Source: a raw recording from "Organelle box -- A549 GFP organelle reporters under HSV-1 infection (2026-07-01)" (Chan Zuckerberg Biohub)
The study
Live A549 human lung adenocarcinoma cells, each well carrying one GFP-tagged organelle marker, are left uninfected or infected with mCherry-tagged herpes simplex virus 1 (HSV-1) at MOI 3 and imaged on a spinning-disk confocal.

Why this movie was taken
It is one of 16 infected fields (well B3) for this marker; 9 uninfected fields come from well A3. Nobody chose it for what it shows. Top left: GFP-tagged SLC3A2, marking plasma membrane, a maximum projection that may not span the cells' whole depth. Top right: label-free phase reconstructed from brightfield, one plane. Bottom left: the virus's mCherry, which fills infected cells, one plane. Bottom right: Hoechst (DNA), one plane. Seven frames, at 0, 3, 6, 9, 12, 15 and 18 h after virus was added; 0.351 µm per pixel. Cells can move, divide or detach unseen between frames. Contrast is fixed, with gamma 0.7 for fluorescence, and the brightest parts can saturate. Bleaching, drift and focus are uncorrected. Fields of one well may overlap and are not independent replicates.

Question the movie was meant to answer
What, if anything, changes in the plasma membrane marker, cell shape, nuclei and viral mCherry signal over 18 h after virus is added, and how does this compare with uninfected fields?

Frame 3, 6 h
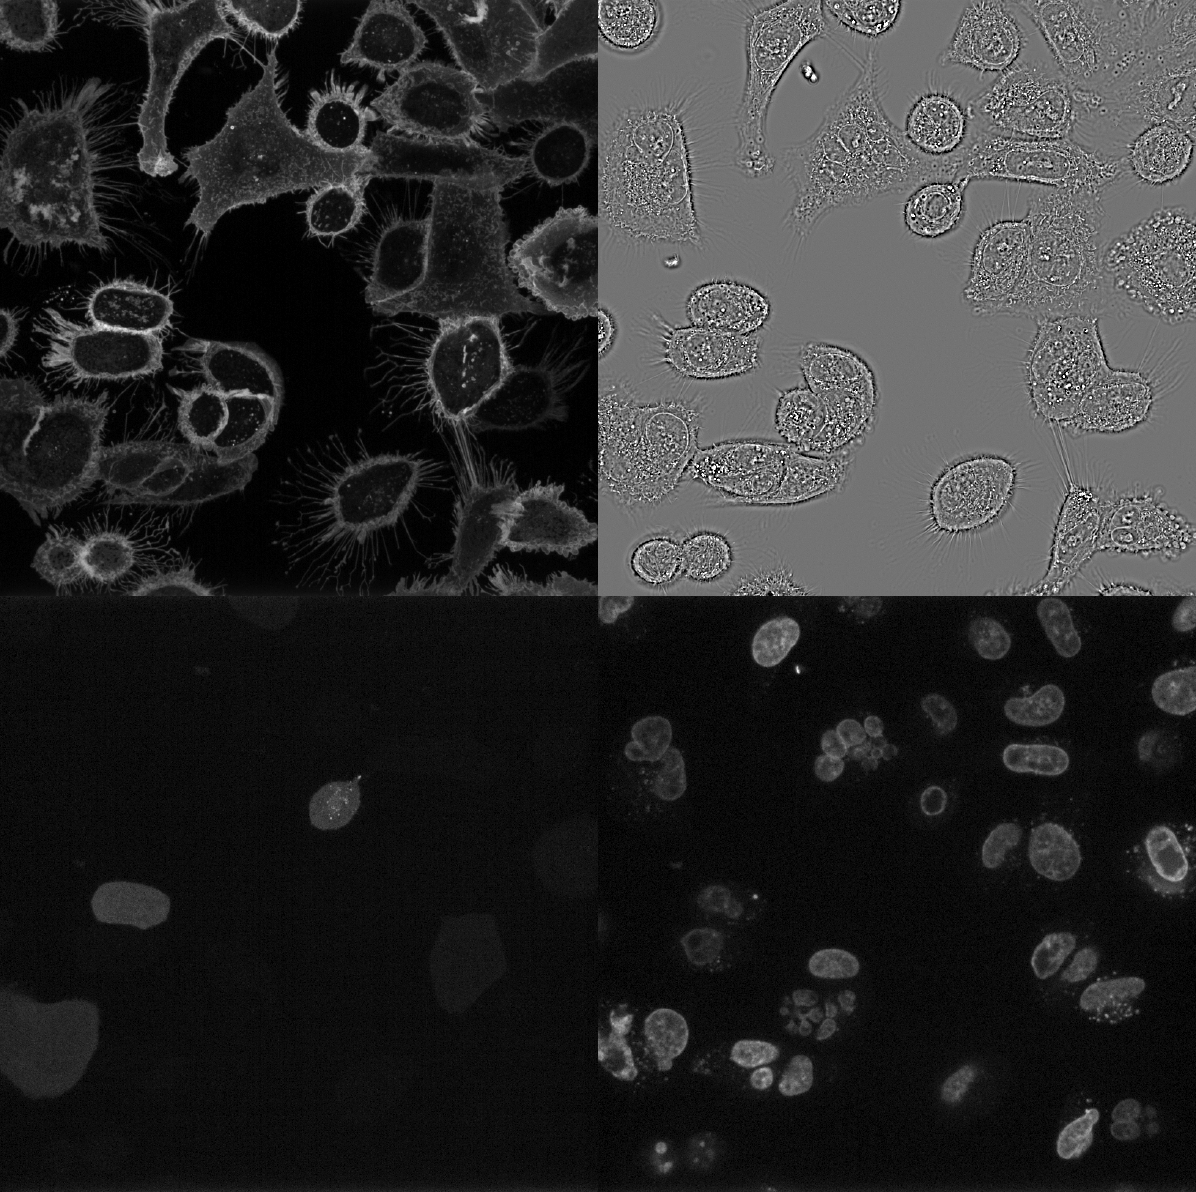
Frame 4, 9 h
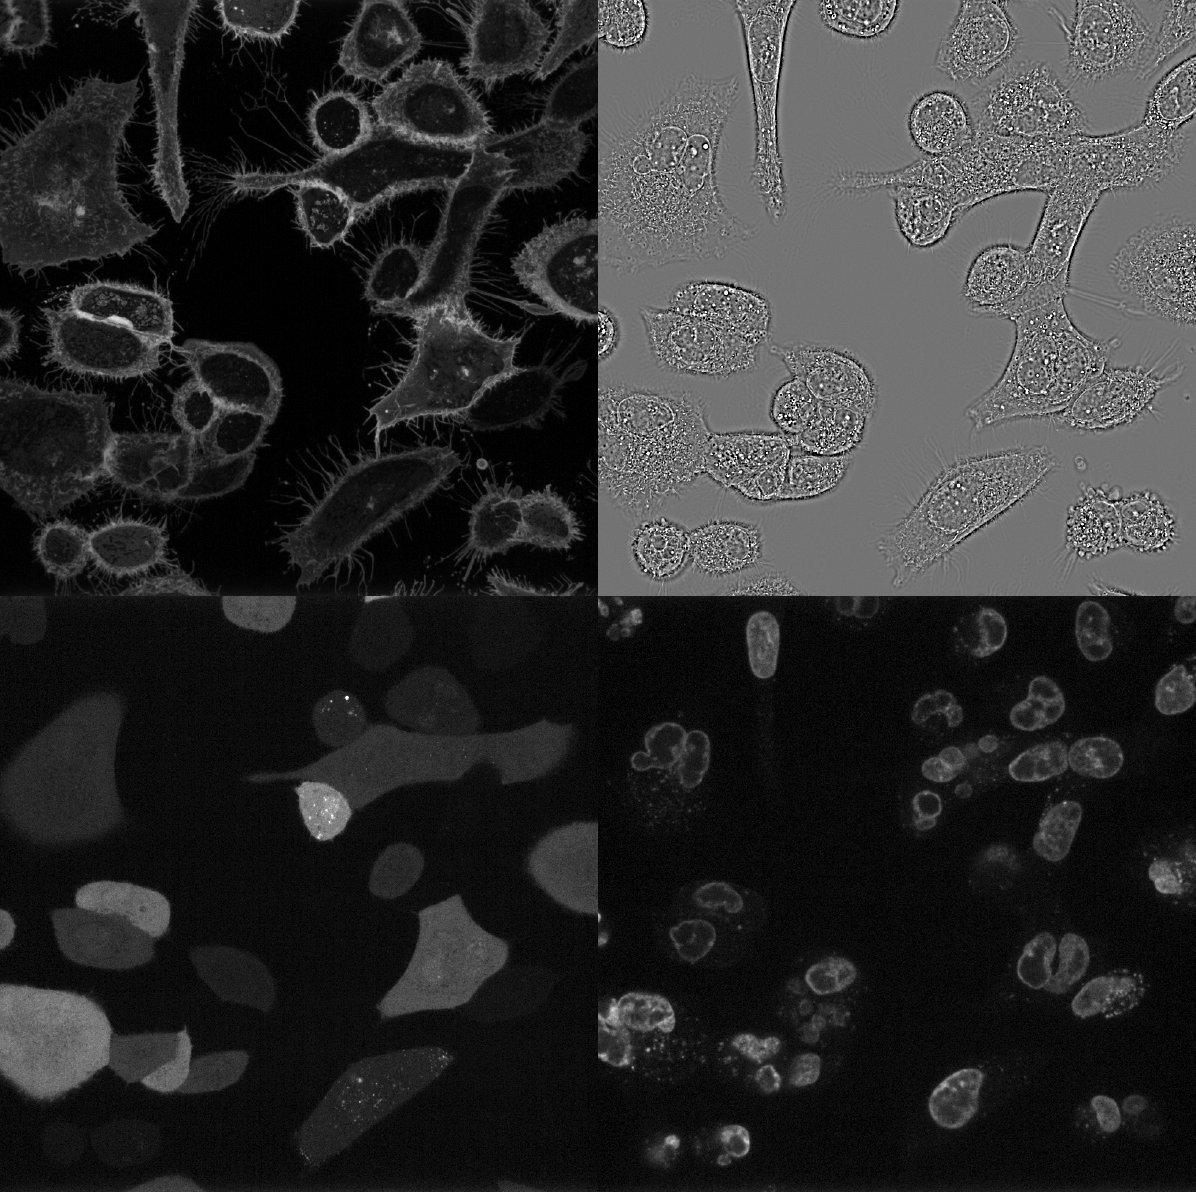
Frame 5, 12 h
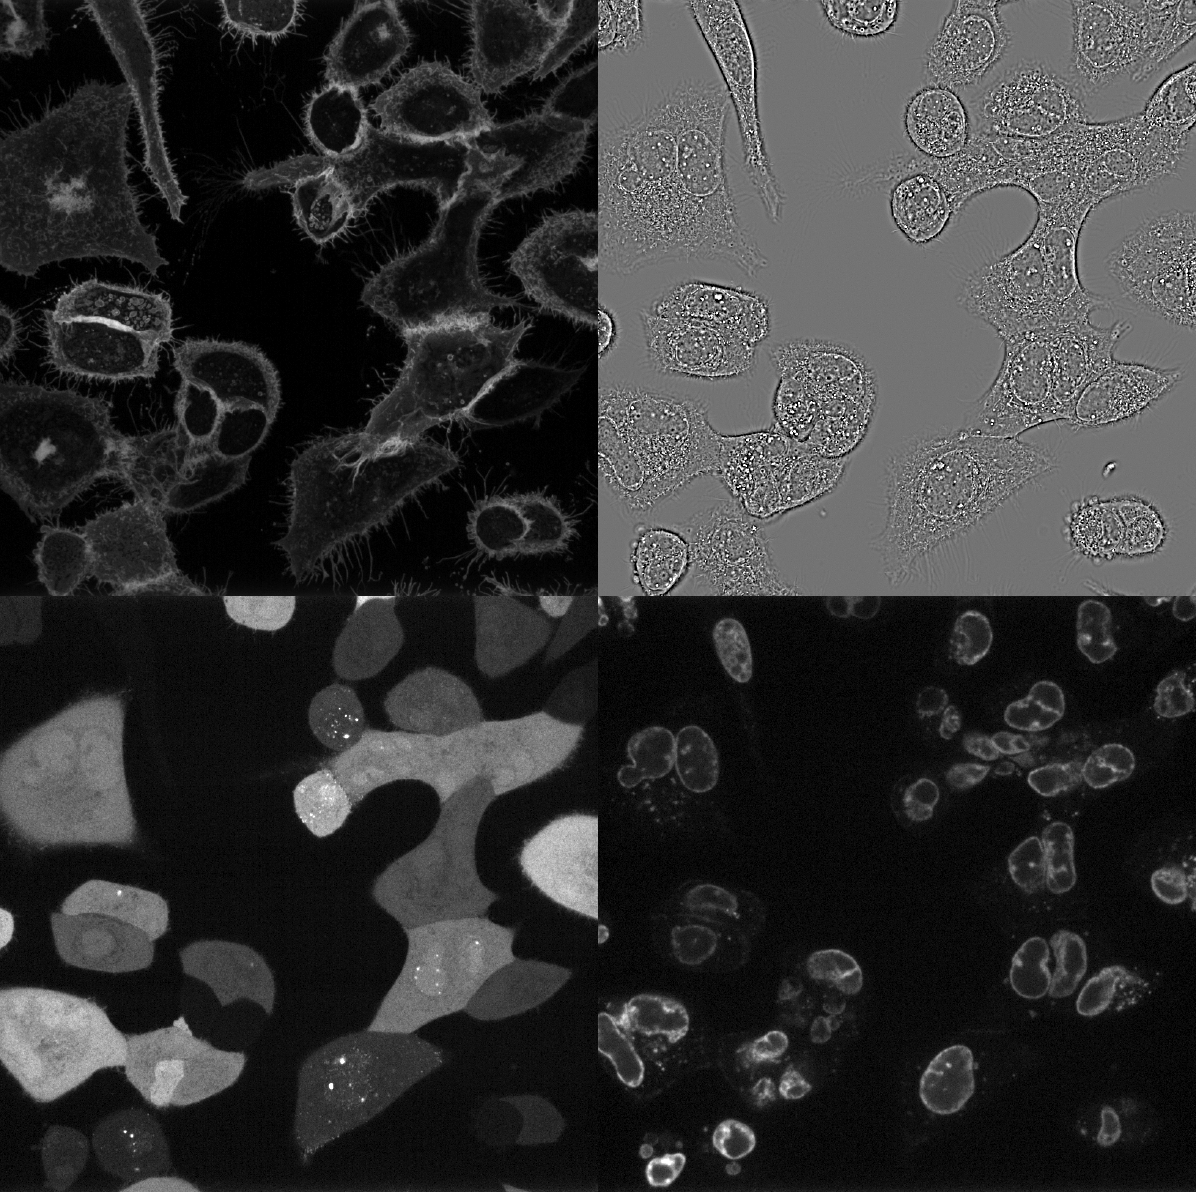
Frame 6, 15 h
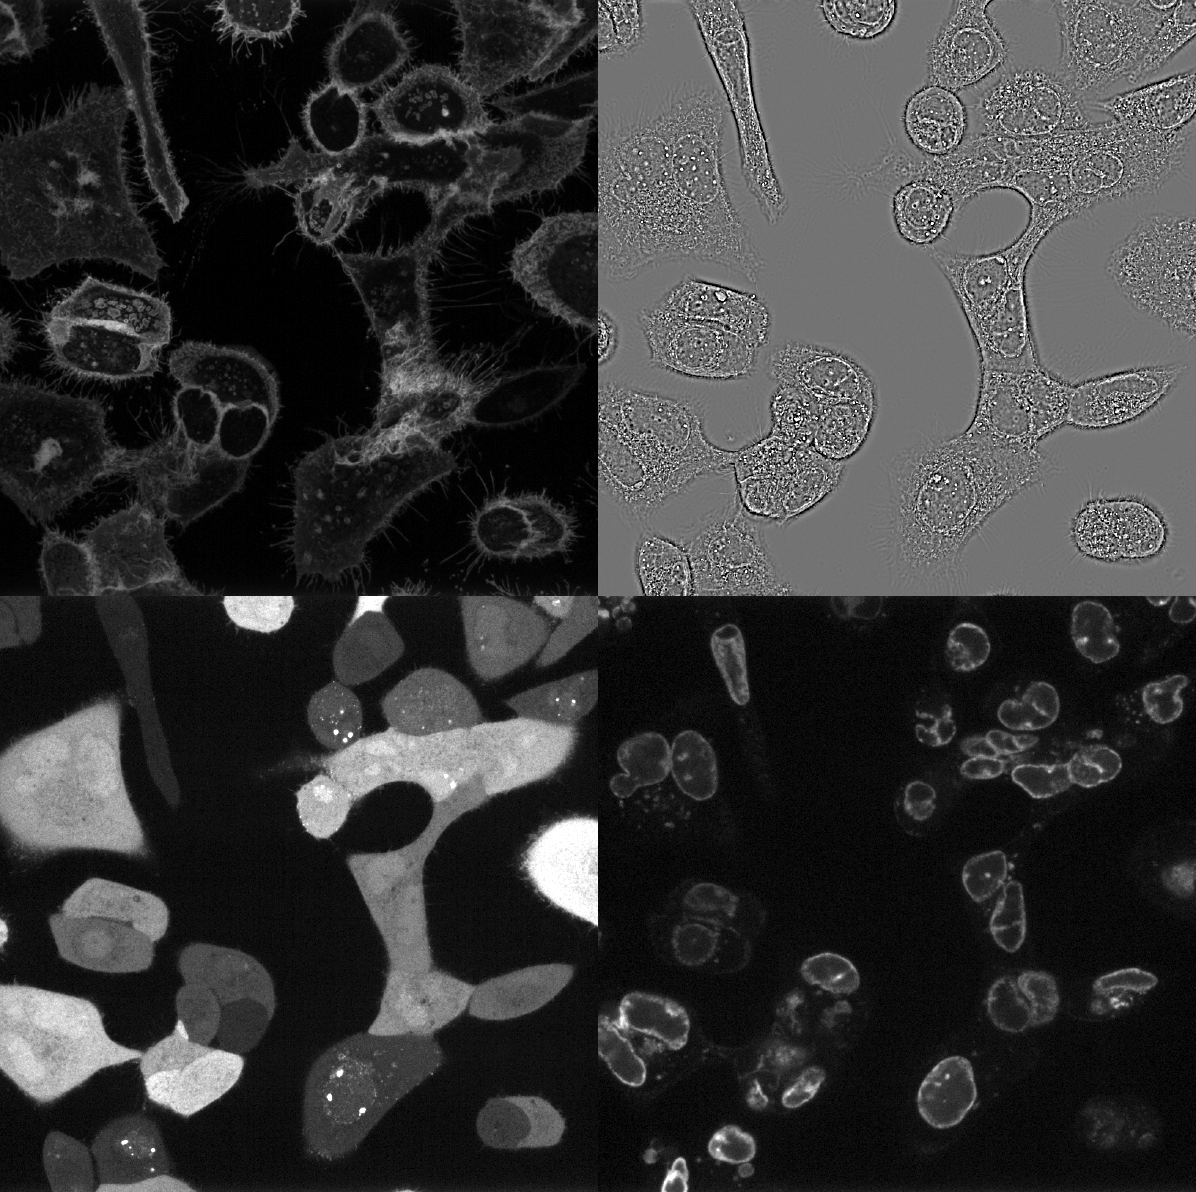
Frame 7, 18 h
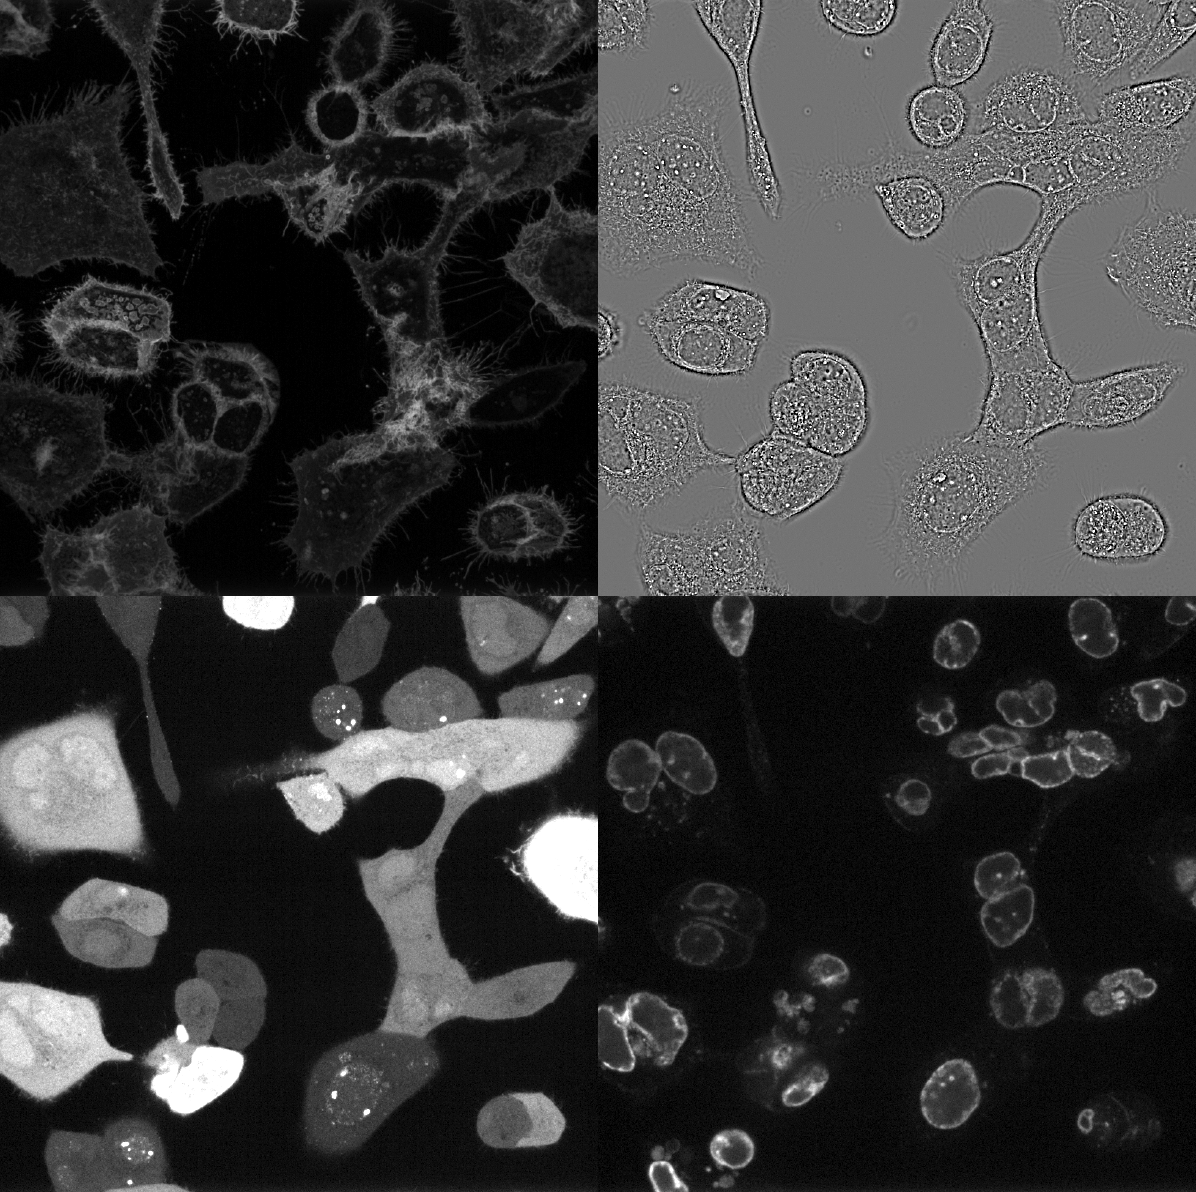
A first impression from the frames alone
Bright mCherry puncta appear in dim cells and seem to coarsen. Frames: the top-centre round cell already has puncta at 9 h while its diffuse mCherry is dim, and by 15–18 h the spots look larger and brighter. The lower-centre cell shows the same combination, whereas the large, much brighter left cell is nearly smooth. So the puncta do not simply follow total mCherry. Inference: these cells may send the tagged product to lysosomes, form condensates or aggregates, or assemble virus differently, perhaps as a restricted infection. A bright diffuse background could hide similar puncta elsewhere.

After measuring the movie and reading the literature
Viral mCherry forms growing spots, mostly inside nuclei
In about 30 of 69 measurable nuclei of herpes-infected lung cells the virus's red tag has gathered into bright spots by 18 hours; the large spots are mostly inside nuclei and usually grow until 15 hours, but they are not a special feature of dim cells.

Two parts of the first reader's account do not hold generally. Spots are not a dim-cell trait: at 18 h they occur in 10 of 34 dimmer and 20 of 35 brighter nuclei over four infected fields, and spot signal per area is highest at the brightest levels that can be judged. The main field alone does lean the reader's way by area. Nor does growth continue to 18 h in the pooled cells: spot signal rose in 8 of 11 linked nuclei from 9 to 12 h and 9 of 12 from 12 to 15 h, but in 6 of 16 after that, with one field (B_3_9) supplying most of both the early rises and the late falls. The very brightest cells cannot be judged because saturation halves detection.

What holds is this. Spots are real: none were detected in two uninfected fields or before mCherry appeared, and all three other infected fields opened show them, though from one well. In three of three cells followed in the main field they grew to 15 h; in the lower-centre cell spot excess went from 5,470 to 32,194 and then levelled. Areas measured below saturation agree, and nuclear sharpness was steady. Spot number did not fall, so fusion is not shown.

The reader missed their location. HSV-1 builds capsids in the nucleus, and 41 of 47 large spots at 18 h, in about 19 nuclei, lie inside an eroded Hoechst outline where 31.2 are expected from nearby pixels of like brightness. That is a significant but modest excess because nuclei fill much of these cells. Overlays show the large spots in cleared nuclear interior, often near the rim, with smaller puncta in cytoplasm and at cell edges. Lysosomes are therefore unlikely for the large spots and untested for the small ones. mCherry and Hoechst are single planes, so projection cannot have made the overlap, although a section has thickness.

By inference, the reporter or its viral fusion partner collects in nuclear aggregates or assembly sites. Nagel and colleagues (PMC3432071) described such aggregates for tagged VP26, varying with tag, cell type and stage. Quality-control domains that trap misfolded GFP are the close rival. The record does not name the tagged protein, so cause, content and effect on virus yield are untested. What is left as new is small: the same A549 cells followed live, with a weak relation to diffuse brightness. The practical message is that this mCherry channel is not a uniform cell fill.

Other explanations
1. Lysosomal or autophagic delivery (reader's idea). Against: 41/47 large spots at 18 h are inside the eroded Hoechst mask. For: 6 of 47 are not, and one optical section leaves some over/under-nucleus ambiguity. About 10% for the large foci; open for the small cytoplasmic puncta. LAMP1/LC3 untested.
2. Nuclear quality-control inclusions (VICE-type) collecting misfolded or surplus reporter. For: nuclear, and VICE domains took up a model misfolded GFP. Against: VICE domains form at 2-3 h at MOI 10, earlier than these foci become visible; later filling is possible. About 25%, overlapping the main class. Hsc70 untested.
3. Restricted infection in dim cells. Against: 10/34 dim-half vs 20/35 bright-half nuclei have foci, and example nuclei with foci show displaced chromatin. About 8%; yield untested.
4. Infection stage or expression level alone. For: pooled rho 0.29. Against: weak, per-field non-significant, and the main field is rho 0.14 at 18 h and -0.15 at 9 h. Contributor only; onset time was not modelled.
5. Imaging artefact: under 3% for existence (0 spots in controls). Focus, single-plane sampling and saturation do affect size, counts and the apparent loss or decline of foci.

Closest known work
Nearest: PMC3432071 (opened). HSV-1 VP26 fluorescent fusions form nuclear aggregates rising over infection (25% of nuclei at 6 h, 70% at 10 h for one GFP fusion); untagged VP26 virus shows a few by 12 h. Same: nuclear foci in a fraction of nuclei, small extra puncta, later increase. Different: known VP26 tag, mostly Vero cells, fixed time points. Left as new: only the same cells followed live in A549, the plateau or decline after 15 h, and the weak relation to diffuse reporter level.
PMC5977239 (opened): VP26-mNeonGreen HSV-2; summarises nuclear aggregates as a persistent problem of earlier VP26 tags, reduced but not eliminated with monomeric proteins. Its own virus lacks them.
PMC2752995 (opened): VICE domains capture misfolded GFP in HSV-1 nuclei; earlier onset, different marker.
PMC7948757 (opened): gC-mCherry is juxtanuclear, then at the membrane, unlike the large foci here.
PMC2913958 (not opened, abstract): mutant HSV-1-UG with nuclear capsid aggregation.

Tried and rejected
- Dim-cell preference: tested by diffuse-level bins and per nucleus; rejected as a general rule, leans that way only in the main field by area.
- Steady growth to 18 h: rejected for the pooled nuclei (6/16 rose after 15 h).
- Coarsening by merging: spot counts did not fall; 3 h single-plane frames cannot follow individual foci.
- All large foci nuclear: my first count (31/31) was narrowed to 41-43 of 47 with an undilated/eroded mask and a wider cell area.
- First nuclear mask over-included background; the second was checked on images and still includes some debris and fragmented nuclei, so fractions are approximate.
- Cyan backgrounds in a check overlays are an integer-wrap error in my display, not used for measurement.
- Could projection or processing create it? mCherry and Hoechst are single planes, not projections; nothing is averaged over time. Downsizing, gamma and saturation alter size and contrast but yield 0 spots in controls.

